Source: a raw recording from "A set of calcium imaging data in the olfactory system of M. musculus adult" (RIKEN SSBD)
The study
In vivo two-photon calcium imaging (Olympus FV1000) at several levels of the adult mouse olfactory system, comparing activity during nasal airflow (natural breathing, artificial sniffing or continuous flow) and during odors at several dilutions.

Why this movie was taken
It is one of many repeated trials, here field posterior3, rate 100 (probably mL/min), trial 3; the same field was also recorded at rates 200 and 300. It was not chosen for its content and may be uneventful. GCaMP (variant not recorded) reports calcium in olfactory sensory neuron axon terminals in glomeruli of the olfactory bulb. Both panels show the same 509 x 509 µm field (1.99 µm per pixel). Left: fluorescence in gray, fixed contrast. Right: dF/F against the mean of 0-9 s, with black no change, red to yellow to white increases (+12, +32, +60% or more), blue to cyan decreases (-10, -20%). There are 104 frames, 0.429 s apart, 0 to 44.2 s, as a 3-frame running mean. Airflow times are not recorded; onset near 13 s is inferred from sampled trials of the series. No motion or bleaching correction was applied; single sniffs cannot be resolved, and fast flicker or banding may be aliasing.

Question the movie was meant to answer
Does calcium in these axon terminals change with nasal airflow at this rate and, if so, where and when?

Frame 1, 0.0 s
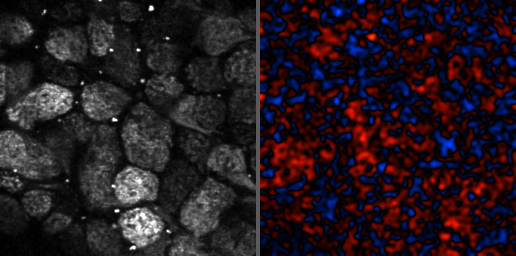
The axon terminals of olfactory sensory neurons fill the glomeruli of the olfactory bulb here, each a compact, finely textured territory roughly 50 to 130 µm across. In the mouse, axons from neurons expressing the same odorant receptor generally converge on one or a few glomeruli per bulb, so neighbouring territories are largely separate receptor channels. Tapering strands joining some glomeruli are probably incoming axon bundles; the dark gaps probably hold unlabelled periglomerular cells and neuropil. Resting GCaMP brightness varies between glomeruli, which may reflect expression, terminal density or depth as much as resting calcium.

Spikes reaching these terminals open voltage-gated calcium channels, driving glutamate release onto mitral, tufted and periglomerular cells, and GCaMP reports that calcium entry. Other work shows that many sensory neurons also respond to mechanical stimulation through the cAMP cascade used for odors, so airflow alone might excite some channels. Residual odor in the air could do the same.

The terminals are now near baseline: dF/F is mostly a fine mixture of small rises and falls that ignores glomerular borders. A weak rise over a large glomerulus at one edge and a few central patches could be spontaneous or breathing-linked input, early bleaching, or noise; one frame cannot distinguish them.

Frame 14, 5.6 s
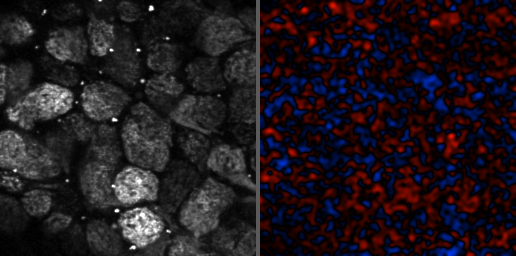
The sensory axon terminals stay at rest, with no glomerulus building a sustained calcium signal before the inferred airflow onset. The left-edge glomerulus I flagged at the start loses its weak rise within about a second. The dim, elongated glomerulus beside the large central one holds a faint rise to about 0.9 s and is back in the background by 2.6 s. These could be small bursts of spontaneous or breathing-driven spikes, but the running mean makes neighbouring frames share data, so brief persistence is weak evidence.

Rises are commoner in the first 1.7 s and small decreases commoner around 4 to 5 s. Because this interval is part of the reference period, a slight early decline would give that pattern; bleaching or settling is as likely as falling input. The decreases at 4.7 s spread in a loose band across several glomeruli, which fits aliased breathing or movement better than suppression of one receptor channel. Resting brightness stays stable, giving a usable baseline.

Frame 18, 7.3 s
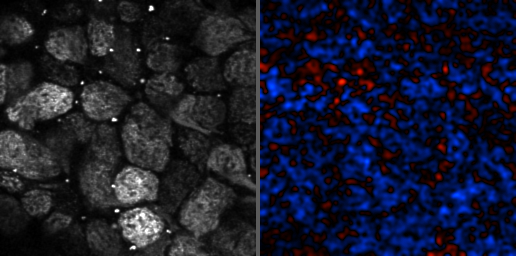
The sensory axon terminals dip slightly across nearly the whole field, before the inferred airflow onset. Small rises predominate around the centre and lower part of the field at 6.0 s; decreases then spread, and by 7.3 s they cover most glomeruli and the gaps between them. A fall shared by so many receptor channels, ignoring glomerular borders, argues against one odorant-receptor population changing its firing. A common breathing-linked drop in input is possible, but a small shift in depth or aliased breathing is at least as likely, since the gaps dim too.

Only the compact, bright glomerulus below the large central one hints at a local event: part of it rises weakly at 6.0 s, fragments at 6.4 s and is gone by 7.3 s. That could be a brief spontaneous burst, though neighbouring territories rose at the same time. Such field-wide swings set a floor: an airflow response must exceed them, last longer or respect glomerular borders.

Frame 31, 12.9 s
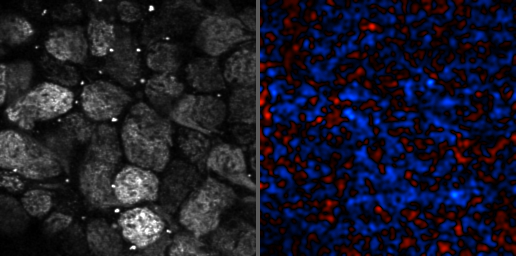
The sensory axon terminals stay at rest up to the inferred airflow onset, and no glomerulus builds a sustained calcium rise. The shared dip I described at 7.3 s is still present at 8.2 s, but by 9.0 s it has broken up into mixed small rises and falls. Recovery within about two seconds argues against bleaching as its main cause and fits a slow breathing-linked swing, aliased breathing or a small depth shift. The recovery is only partial: the glomeruli together slide again, from about -0.6% at 9.4 s to about -1.5% at 12.0 to 12.9 s, so a slow shared loss may lie under the swings.

At 10.3 to 11.2 s, weak rises gather among the upper glomeruli while a band of falls crosses the middle of the field, both running over gaps; neither marks activity in one receptor channel. At 12.0 s, small rises sit directly beside falls around the very bright left-side glomerulus, which suggests slight tissue movement more than calcium entry. The slight central decreases at 12.9 s lie within this earlier range, so airflow-driven input is not yet evident.

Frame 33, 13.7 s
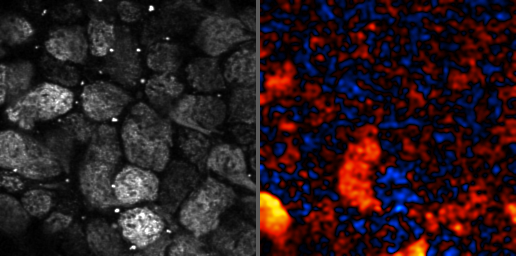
The sensory axon terminals of a few glomeruli now load with calcium, at the time inferred for airflow onset. The dim glomerulus in the lower-left corner leads, filling by 13.3 s at about +10% and averaging roughly +20 to +25% at 13.7 s, higher in its brightest part. Other territories follow at 13.7 s: the dim elongated glomerulus beside the large central one reaches about +11%, and small ones at the bottom and right edges nearly +20%; a weaker rise begins in a left-edge glomerulus. These signals exceed the earlier swings and stop at glomerular borders: the compact bright neighbour of the elongated glomerulus stays near -3%, where it already was. That favours spikes arriving in particular receptor channels over tissue movement.

The sensory neurons feeding these glomeruli are probably excited by airflow, mechanically or through residual odor; the frames cannot separate these. The one-frame lead may mean faster or stronger drive, although the running mean blurs onset times. Because the detector offset stays in the baseline, the true relative rise in the dimmest glomeruli is probably larger than dF/F shows.

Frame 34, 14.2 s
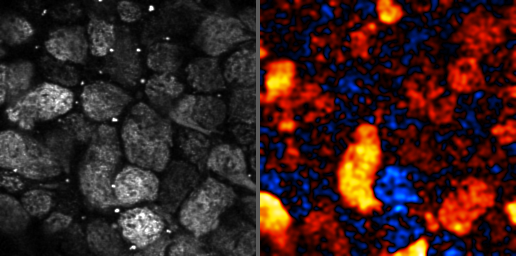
The sensory axon terminals of more glomeruli are now taking up calcium, and the response differs by receptor channel. The elongated glomerulus climbs steeply to about +25% along its whole length, and the left-edge, bottom-edge and right-edge glomeruli strengthen to roughly +20 to +35%. The lower-left leader still rises, to about +28%. A small round glomerulus at the top edge and the large one at lower right join in, the latter only moderately, while the large central glomerulus stays near baseline. Staggered recruitment probably reflects different sensitivity to airflow or residual odor, though the running mean smooths the rise.

The compact bright neighbour of the elongated glomerulus now falls to about -6 or -7% across most of its territory, beyond the earlier field-wide swings, and a weaker decrease begins in the very bright glomerulus below it. Their sensory neurons may be firing less; in other work odors inhibit some receptor neurons directly (PMC4826873). Presynaptic GABA-B inhibition is also possible, but it is reported to act largely within an active glomerulus (PMC7335155), so it explains a fall in an unexcited one less easily. Dopaminergic short-axon cells, which link many glomeruli, are another route (PMC7304284).

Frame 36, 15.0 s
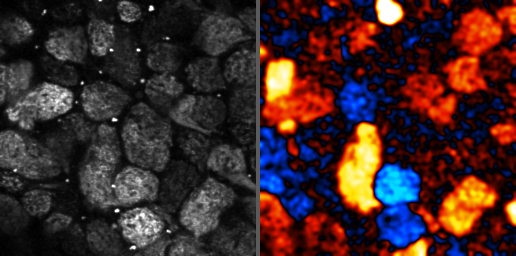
The sensory axon terminals now separate into channels that gain calcium, lose it or have already peaked. The small top-edge glomerulus climbs to the +60% limit across its core, and the large lower-right one nearly doubles its rise to about +23%. The left-edge and right-edge glomeruli reach about +45%. The elongated glomerulus rises quickly, then levels off near +36%. The lower-left leader instead drops to about +12%, so its drive was brief: its receptor neurons may be adapting, or a pulse of residual odor may have passed.

The compact neighbour deepens to about -16%, while the very bright glomerulus below it reaches about -8%, and a round one above the elongated glomerulus and the large left-edge territory also dim. Since several decreases now fill glomerular borders, a tissue shift is less likely. These terminals must have had some resting calcium entry to lose. Steady, glomerulus-specific basal activity is known from awake mice (PMC13116878). Reduced receptor-neuron firing or presynaptic inhibition could cut it, and the frames cannot tell which.

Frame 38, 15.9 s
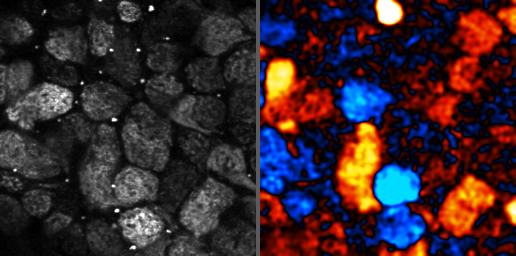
The sensory axon terminals have passed their shared upswing. Gains shrink in several receptor channels while losses deepen in others. The elongated glomerulus falls from about +36% to +25%, more along one flank than through its core, and the left-edge and lower-right glomeruli ease. The lower-left leader is down to about +6%, and weaker responders on the right fade. The small top-edge glomerulus stays beyond the scale; its fluorescence has only now reached its peak, roughly triple the resting level as displayed, so the decline is not equal everywhere. Receptor-neuron adaptation, falling residual odor or growing presynaptic inhibition could each contribute.

The compact neighbour now reaches about -20% almost uniformly, where the scale hides any further fall. The round glomerulus above the elongated one deepens to about -13% across its full territory, and another in the upper-left corner begins to dim. This gradual fall fits resting calcium entry being cut while terminals clear calcium and GCaMP slowly releases it. Slight darkening in some gaps leaves room for a small common component, such as neuropil signal or breathing.

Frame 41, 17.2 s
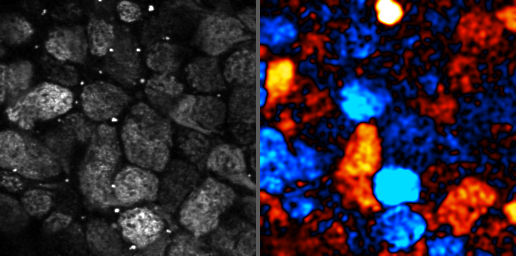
The sensory axon terminals keep shifting toward less calcium, steadily rather than in a step. The elongated glomerulus slips to about +17%, and the left-edge and lower-right responders also weaken. The small top-edge glomerulus still lies near or above +60% in its core, but its raw fluorescence is already falling from its peak.

Decreases deepen and recruit more territories. The round glomerulus above the elongated one nears -20% in its core, the very bright lower one reaches about -13%, and a bottom-edge glomerulus turns negative from 16.3 s, reaching about -11%. Two channels reverse sign: the narrow bright glomerulus near the top edge and a small one to the right of the round glomerulus, which had gained nearly +10% at about 14.6 to 15.0 s, cross below baseline from about 16.3 s. Brief excitation there gives way to loss, so the two effects can follow one another in the same terminals. The large central glomerulus, previously near baseline, now dips weakly across most of its outline.

Spreading presynaptic inhibition or reduced receptor-neuron firing could explain this, but a small common loss, from bleaching, blood-flow changes or depth, may add to it. The strong, bordered decreases still require channel-specific effects.

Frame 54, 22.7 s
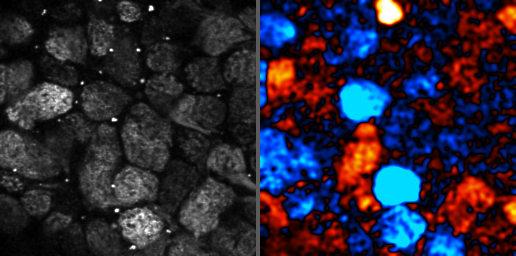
The sensory axon terminals have moved from a fast onset into a slow, channel-specific drift. Gains wane over these five seconds: the elongated glomerulus falls to about +13% and becomes patchier, and the left-edge and lower-right responders weaken to about +16% and +9%. The small top-edge glomerulus stays largely near or beyond the scale limit. This slow partial decline fits receptor-neuron adaptation under continuing drive, though the airflow end is not recorded.

Decreases mostly deepen. The round glomerulus above the elongated one joins the compact neighbour near or below -20%; raw fluorescence in both levels off about a third below rest as displayed. The very bright lower one reaches about -15%, and the two territories that reversed sign settle near -10%. Lasting loss probably means sustained reduction of resting input or release-site calcium entry, not a brief pause in firing.

The large central glomerulus stays only weakly negative and the left-edge decrease does not deepen, so bleaching shared across the field cannot explain most of this, although it may contribute.

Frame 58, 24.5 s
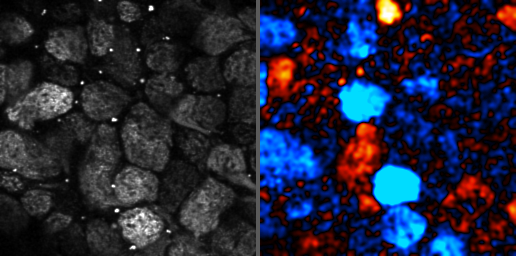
The excited sensory axon terminals are losing calcium faster than in the preceding slow drift, mainly after 23.6 s. The small top-edge glomerulus comes back within the scale, averaging about +35%, and the elongated glomerulus falls to roughly +8%, keeping its strongest signal in its upper half and at its lower tip. The right-edge, lower-right and left-edge responders weaken too, and the lower-left leader drops from about +6% to just below baseline. A joint decline across separate receptor channels fits a falling shared drive, perhaps airflow ending or residual odor clearing, with terminals extruding calcium as spikes stop. Continued adaptation or a small field-wide decrease could also contribute.

Most inhibited channels do not yet recover alongside them. The compact neighbour and the round glomerulus stay near or below the -20% limit, and their raw fluorescence has not turned upward, so their loss outlasts the first fall of excitation. Only the very bright lower glomerulus edges up, from about -15% to -13%. The large left-edge decrease looks more uniform but keeps about the same mean depth.

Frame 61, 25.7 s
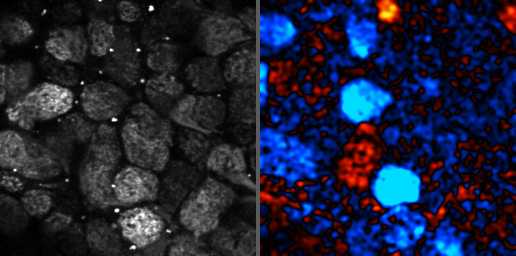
The sensory axon terminals are now returning toward baseline from both directions, which fits a shared drive ending. The small top-edge glomerulus falls to roughly +16%, the elongated one breaks into patches averaging about +5%, and the left-edge and lower-right responders nearly merge with the background flicker. Their terminals are probably clearing calcium faster than the remaining spikes bring it in.

The inhibited channels begin to recover, but unevenly. The very bright lower glomerulus regains fluorescence first, becoming patchy and shallower at about -9%, and the large left-edge decrease weakens too. By 25.7 s one flank of the round glomerulus rises back within the scale. The compact neighbour stays almost entirely at its limit, but its raw fluorescence is already climbing at much the same pace as the round one's. Resting calcium entry may be resuming as receptor-neuron firing recovers or presynaptic inhibition lifts.

These opposite changes argue against bleaching or a depth shift as the main cause, though faint dimming in the upper-right field leaves room for a small common loss.

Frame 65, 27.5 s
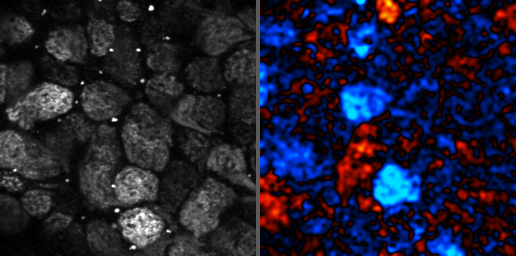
The inhibited sensory axon terminals are steadily regaining calcium, while the decline in the excited ones has largely stalled. The round glomerulus leaves the -20% limit over most of its area by 27.0 s and reaches about -13%. The compact neighbour leaves it later, reaching about -16%, but because it fell further on this scale: by raw fluorescence both have regained about 40% of their loss. The very bright lower glomerulus is almost at baseline, so recovery does differ between channels. Resting spike input or release-site calcium entry is probably resuming.

The elongated glomerulus holds at about +5%, and the small top-edge one changes little, near +14%. The left-edge glomerulus that had been strongly excited passes slightly below baseline. The lower-left leader climbs again to about +6%, more in its core, so its receptor neurons may be receiving fresh drive, perhaps from breathing or residual odor, or rebounding as airflow stops. A small common upward drift could add to these changes, but the persistent left-edge and bottom-edge decreases show that recovery remains channel-specific.

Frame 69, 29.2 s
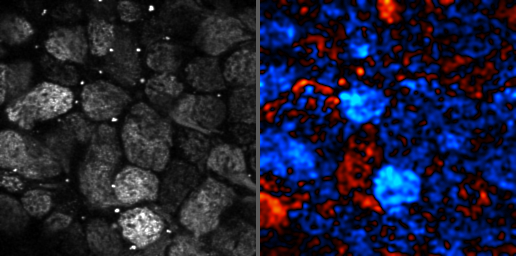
The inhibited sensory axon terminals continue toward baseline, though a small tissue movement now probably distorts the signal. The bottom-edge decrease shrinks most, from about -11% to -4%, and the compact neighbour becomes slightly shallower and patchier, near -14%. Among the excited channels, the small top-edge glomerulus weakens to about +9%, consistent with terminals clearing calcium as drive falls. The elongated glomerulus slips only from about +5% to +4%, no more than the field as a whole. The left-edge glomerulus that was strongly excited now sits near -6%, an undershoot that suggests its input has dropped below its resting level. The lower-left leader keeps a gain averaging about +8%, suggesting renewed or sustained drive to that channel.

From 28.3 s, a thin rise follows the upper rim of the very bright left-side glomerulus without filling it, while nearby bright specks also rise. Calcium entering terminals throughout that glomerulus should not be confined to one edge, so slight displacement or refocusing is likelier. The round glomerulus's deepest loss also moves from its lower to its upper flank, making its recovery uncertain. Broad weak dimming on the right at 29.2 s fits the same shift or a breathing swing.

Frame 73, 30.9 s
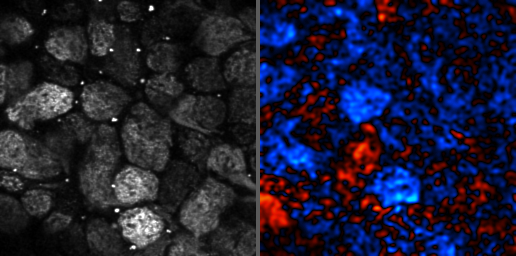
The inhibited sensory axon terminals keep regaining calcium, and the tissue displacement I suspected appears to reverse. The compact neighbour climbs gradually from roughly -14% to about -9%, becoming mottled, while the round glomerulus evens out near -9%. Its lopsided deep flank fades along with the rim signal of the very bright left-side glomerulus and the nearby specks, so that asymmetry was probably movement; the recovery I called uncertain now looks real. The large left-edge decrease also shrinks to patches, consistent with resting spike input or release-site calcium entry resuming.

Among the excited channels, the small top-edge glomerulus slips to about +5%, as expected if its terminals clear calcium under weakening drive. The elongated glomerulus has stopped falling, averaging about +4% with its upper half near +6%, and the lower-left leader holds about +8%. Low-level receptor-neuron input may sustain them, though residual displacement could shape the elongated one's unevenness. Weak rises and falls elsewhere remain within the earlier background swings.

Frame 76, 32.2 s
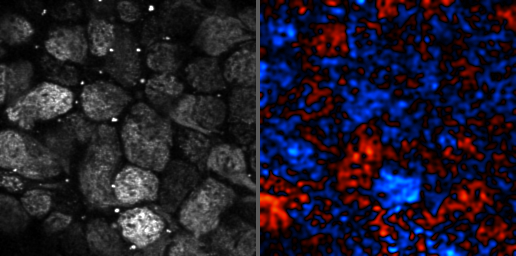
The inhibited sensory axon terminals now recover at different rates. The round glomerulus climbs from about -9% to roughly -5%, mostly by 31.8 s, and its outline starts to merge with the background. The large left-edge decrease contracts to a small core. The compact neighbour instead stalls near -9%, so its resting calcium entry is probably still reduced, by weaker receptor-neuron firing or lingering presynaptic inhibition. A simple common upward drift would not spare it.

The elongated glomerulus holds near +4 to +5% and the lower-left leader near +8%, suggesting low-level input continues, while the small top-edge glomerulus slips a little further. A glomerulus in the upper left, between the corner one and the narrow bright one, gains a weak rise averaging about +4% from 31.3 s that stops sharply at its right border. The lower-right responder also shows patchy weak gains. Both could be spontaneous or breathing-driven spikes, but they lie close to the earlier background swings.

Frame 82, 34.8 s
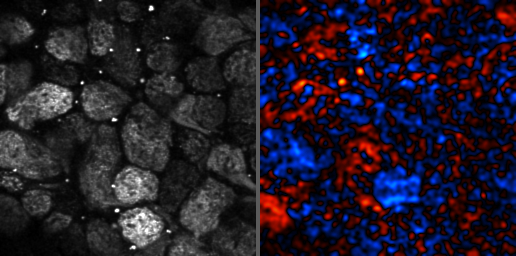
The excited sensory axon terminals are close to rest, while some inhibited channels nearly stop recovering. The elongated glomerulus holds near +5% until about 33.5 s, then becomes patchier at about +4%. The small top-edge glomerulus rises briefly to about +7% near 33.3 s and then nears background, and the lower-right responder's patchy gains fade, consistent with terminals clearing calcium as input wanes. The lower-left leader still averages about +7 to +8%, so its receptor neurons probably keep some drive.

The compact neighbour improves only slightly, to about -7%, across its territory, and the large left-edge decrease spreads again from its core. Resting calcium entry may still be reduced there, but tissue displacement complicates the left-edge change: from 33.5 s the upper-rim signal on the very bright left-side glomerulus returns, nearby specks rise steadily, and the lower part of the narrow bright glomerulus falls to about -7%. The upper-left glomerulus next to it keeps its weak rise, near +5%. A gain bordering a loss at this moment fits displacement as well as spikes, so its origin stays open.

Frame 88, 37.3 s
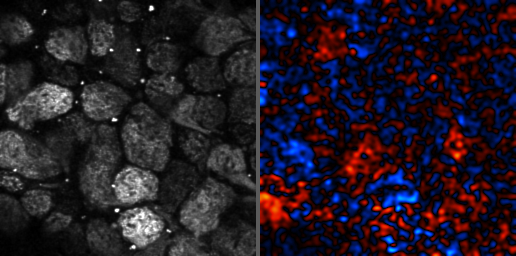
The sensory axon terminals stay near rest, with low-level input in a few receptor channels and uneven recovery in the compact neighbour. Its decrease fills the territory until about 36.0 s, then opens from within, leaving an upper arc and a lower patch that average about -4% by 37.3 s. Resting calcium entry may be returning, but fine rises and falls now intermingle in the very bright glomerulus below, so slight movement could be shaping this pattern.

The earlier displacement largely reverses: the bright specks and the left-side glomerulus's rim signal fade by 36.9 s. Yet the upper-left rise persists near +4 to +5%, which favours a weak spike-driven origin over movement. The lower-left leader keeps about +8% and the elongated glomerulus's upper half about +5 to +7%, while the left-edge decrease also persists.

From 36.5 s, a small dim glomerulus on the right rises in patches, averaging about +7% at 37.3 s, and the lower-right responder shows weak, scattered gains. Spontaneous or breathing-linked spikes could cause both, but neither yet shows a clear whole-glomerulus response.

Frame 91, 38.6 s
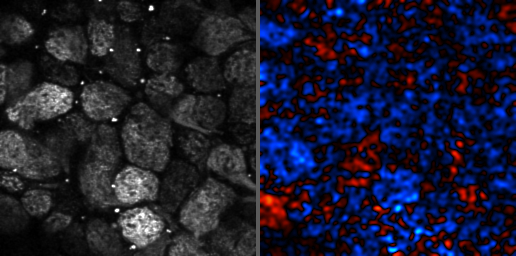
The sensory axon terminals dip slightly together, gaps included, as they did around 7.3 s. Weak decreases spread from 37.8 s and cover most of the middle and upper field by 38.6 s, with the glomeruli together falling by about 2%. A breathing-linked fall in input, aliased breathing or a small depth change could produce this; it need not mean that any receptor channel has changed its firing.

Against this shift, the compact neighbour's decrease closes over its interior again, to about -6%. That is no more than the shared dip adds, so this change says little about its resting input. The very bright glomerulus below keeps nearly the same fine pattern of rises and falls, which fits a lasting small displacement from baseline better than ongoing activity.

The lower-left leader still holds about +5 to +6% and the elongated glomerulus keeps a weaker upper-half gain, so some local drive probably persists. The small right-hand glomerulus breaks into spots and the upper-left rise shrinks, leaving no clear whole-glomerulus response in either.

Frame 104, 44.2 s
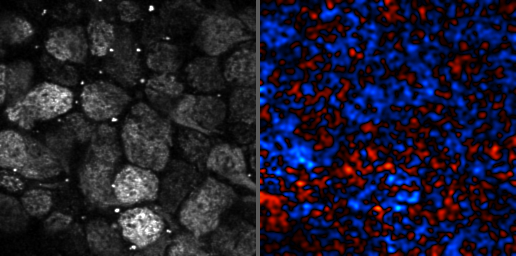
The sensory axon terminals end the trial near rest, with weak residual signals in a few receptor channels. The shared dip breaks up by 40.3 s, again within about two seconds, which fits breathing, aliasing or a small depth swing. As it lifts, the compact neighbour's decrease fragments, and by 42.5 s that glomerulus is mostly mixed with background near -2%, though patches return by 44.2 s. Its resting calcium entry has probably nearly recovered.

The left-edge decrease keeps a core near -6%, so reduced input may persist there, but bleaching or displacement could also hold it down. The lower-left leader weakens to about +4%, and the elongated glomerulus keeps only traces of its gain. The field as a whole ends only one to two percent below its start on this scale, so any shared bleaching is small. The upper-rim and speck signals flare at 42.5 s and fade by 44.2 s, so tissue movement recurs.

Across the trial, the strong, bordered gains and losses near 13 s, mostly reversed after 24 s, support channel-specific responses at the inferred airflow time. This single trial cannot separate mechanical drive from residual odor.

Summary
Olfactory sensory neurons sharing a receptor generally send axons to the same few glomeruli. Spikes there open calcium channels, and GCaMP reports the entry. Until about 13 s the terminals stay near baseline, apart from weak field-wide swings that ignore glomerular borders. From 13.3 s several glomeruli gain calcium. The lower-left leader starts and fades first, peaking near +28% at 14.2 s. The elongated glomerulus reaches about +36% at 14.6 to 15.0 s, left-edge and right-edge ones about +45%, and the small top-edge one exceeds +60%. From 14.2 s the compact neighbour loses calcium, and other glomeruli follow, two passing -20%. Two glomeruli gain briefly, then lose calcium. Gains wane while losses deepen. After 23.6 s gains collapse; from about 24.5 s most losses begin to reverse, as if a shared drive had ended. Most channels are near rest by 35 s, with weak residuals to 44.2 s. Neuronal adaptation and presynaptic inhibition may shape these responses, but neither is measured. Slight displacement complicates the small late changes; shared bleaching is at most a few percent.

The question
Largely yes. Terminal calcium changes strongly at the inferred airflow time, in specific glomeruli and in both directions. The 0.0 s frame shows no such pattern, 14.2 s shows bordered gains beside the compact neighbour's early loss, and 24.5 s shows waning gains with mature losses. At 30.9 s recovery is well under way, and by 44.2 s it is nearly complete. Where and roughly when are therefore clear, within the blur of the running mean. The three other trials at this rate repeat the pattern across glomeruli almost exactly, with the same timing, whereas their weak pre-onset swings do not match; this ties the response to the stimulus. In one trial each at rates 200 and 300 the pattern is related but different: the left-edge and lower-right gains are larger and last longer, and the lower-left leader turns negative. The cause is not settled: airflow times are unrecorded, and residual odor could contribute. Weak changes after 28 s overlap background swings and movement.

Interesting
1. Some glomeruli lose calcium for over ten seconds, directly beside an excited one. The losses recur in every trial compared, so they are real; the mechanism is unknown. Reduced receptor-neuron firing is somewhat favoured, because presynaptic GABA-B inhibition is reported to act largely within a glomerulus (PMC7335155), though dopaminergic short-axon cells could reach across glomeruli (PMC7304284). Applying GABA-B and D2 antagonists to the bulb, with recordings from the epithelium, could separate them.

2. Strong gains favour dim glomeruli, and the deepest losses fall in brighter ones. High tonic input may leave more calcium to lose. The unsubtracted detector offset understates changes in dim glomeruli, so it should not create this trend, but expression and depth could, and the very bright left-side glomerulus gains modestly, about +10 to +15%. Confidence is moderate for the trend and low for the cause. Comparing absolute changes, resting calcium with a ratiometric sensor, and fluorescence after naris closure would test it.

3. The lower-left leader responds early, drops by 15.0 s, dips to baseline near 24.5 s, then climbs again to about +8%. All four trials at this rate do this, so the time course is well supported. At rates 200 and 300 its brief gain turns into a loss of about 12 to 15% that long outlasts the others' gains. Excitation overtaken by inhibition, with a rebound once drive ends, would fit; a returning odor pulse would fit less well, but neither is shown. Filtered air, varied airflow duration and logged flow would test it.

